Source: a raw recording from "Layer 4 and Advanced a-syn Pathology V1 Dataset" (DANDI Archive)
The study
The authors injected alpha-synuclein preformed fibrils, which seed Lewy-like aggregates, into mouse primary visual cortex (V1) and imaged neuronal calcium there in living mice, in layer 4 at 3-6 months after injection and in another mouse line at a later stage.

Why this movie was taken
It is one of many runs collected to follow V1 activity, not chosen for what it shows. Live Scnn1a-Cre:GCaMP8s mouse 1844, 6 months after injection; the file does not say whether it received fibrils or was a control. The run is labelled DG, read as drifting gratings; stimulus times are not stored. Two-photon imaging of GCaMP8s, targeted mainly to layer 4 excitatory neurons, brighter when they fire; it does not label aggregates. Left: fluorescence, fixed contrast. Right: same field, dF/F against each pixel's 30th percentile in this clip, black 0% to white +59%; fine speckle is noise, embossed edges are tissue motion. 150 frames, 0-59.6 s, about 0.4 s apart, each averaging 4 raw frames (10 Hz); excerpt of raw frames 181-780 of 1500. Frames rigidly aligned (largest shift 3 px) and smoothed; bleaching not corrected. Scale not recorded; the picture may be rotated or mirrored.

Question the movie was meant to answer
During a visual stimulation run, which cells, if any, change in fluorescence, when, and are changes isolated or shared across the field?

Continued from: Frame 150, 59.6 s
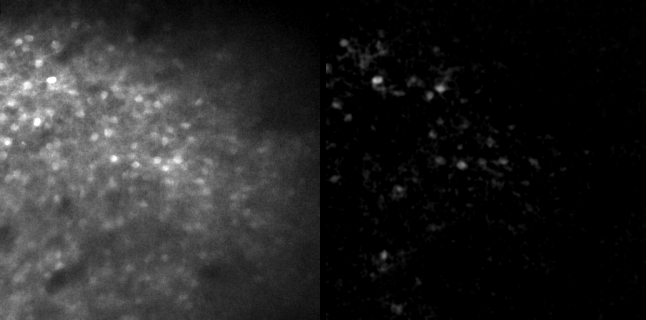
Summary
Layer 4 excitatory neurons receive visual input from the thalamus, amplify it through recurrent connections under local inhibition, and pass it to layer 2/3. Firing admits calcium, which GCaMP8s reports with a brightening that fades as the cell clears it.

Here a small, changing subset of labelled neurons was active at any moment, at most about 25 of some 200 followed. Several separated neurons rose almost together at 7.6-8.0 s, then dispersed by 10.0 s. Other sparse groups rose at 13.6, 16.4, 31.2, 33.6, 44.4-45.6 and 47.6 s. An upper-left neuron stayed strongly active from 16.8 to 18.0 s, and again from 23.6 s, joined by a neighbour by 25.2 s. Activity nearly vanished at 54.8 s, then a last scattered group formed by 59.6 s.

Diffuse signal also rose and fell across the field. Most of its sharp falls, as at 2.4, 14.0, 34.0, 38.0, 42.4 and 54.0 s, fit one 4 s rhythm. They are proportional to local brightness and leave somata sharp and in place, so shared neuropil activity explains them better than motion. True blurring came at 22.8 and 46.8 s. Fluorescence also sank by about 15% over the minute, through bleaching or slow drift.

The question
The movie answers this in good part. Cell changes are sparse, and mostly isolated or staggered: scattered compact somata rise while most neighbours stay near baseline, as at 0.0, 11.6 and 59.6 s. Some are shared by separated cells, at 7.6-8.0, 13.6, 16.4, 31.2, 33.6 and 47.6 s. A weaker change is shared by the whole field, neuropil and somata together, at a 4 s period. The same period appears in four other grating runs of this study but not in the one spontaneous run compared, so it is probably set by the stimulus. In layer 2/3 of mouse V1, gratings drive neuropil more reliably than single cells (PMC5519560). Without stimulus times, no cell's response can be tied to a particular grating, and stimulus-paced arousal is not excluded. Without treatment or a comparison animal it says nothing about alpha-synuclein.

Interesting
1. The upper-left neuron and one below it overlapped near 17 s and at 25.2 s, suggesting shared tuning or connections. Confidence is low: their correlation over the clip (about 0.38) is only borderline against time-shifted data, the lower cell was also active without the upper at 0.0, 8.4 and 15.2 s, and it returned more than a second later. Test pairwise correlations over all 1500 raw frames, with the shared signal regressed out.

2. Some neurons flared briefly (11.2 s), while others stayed raised for seconds (40.4-43.2 s). This could reflect different input or excitability, or a repeated stimulus. Different durations are fairly sure; their cause is not. Test with stimulus-aligned trials, spike inference and targeted electrophysiology.

3. The 4 s rhythm appears in diffuse signal and in somata measured against their surroundings, and cell onsets are rare just after each fall. Stimulus pacing is fairly likely; whether neuropil reports thalamic axons, local dendrites or arousal is unknown. Test with recorded stimulus times, blank trials, pupil and running records, and compare fibril with control mice.

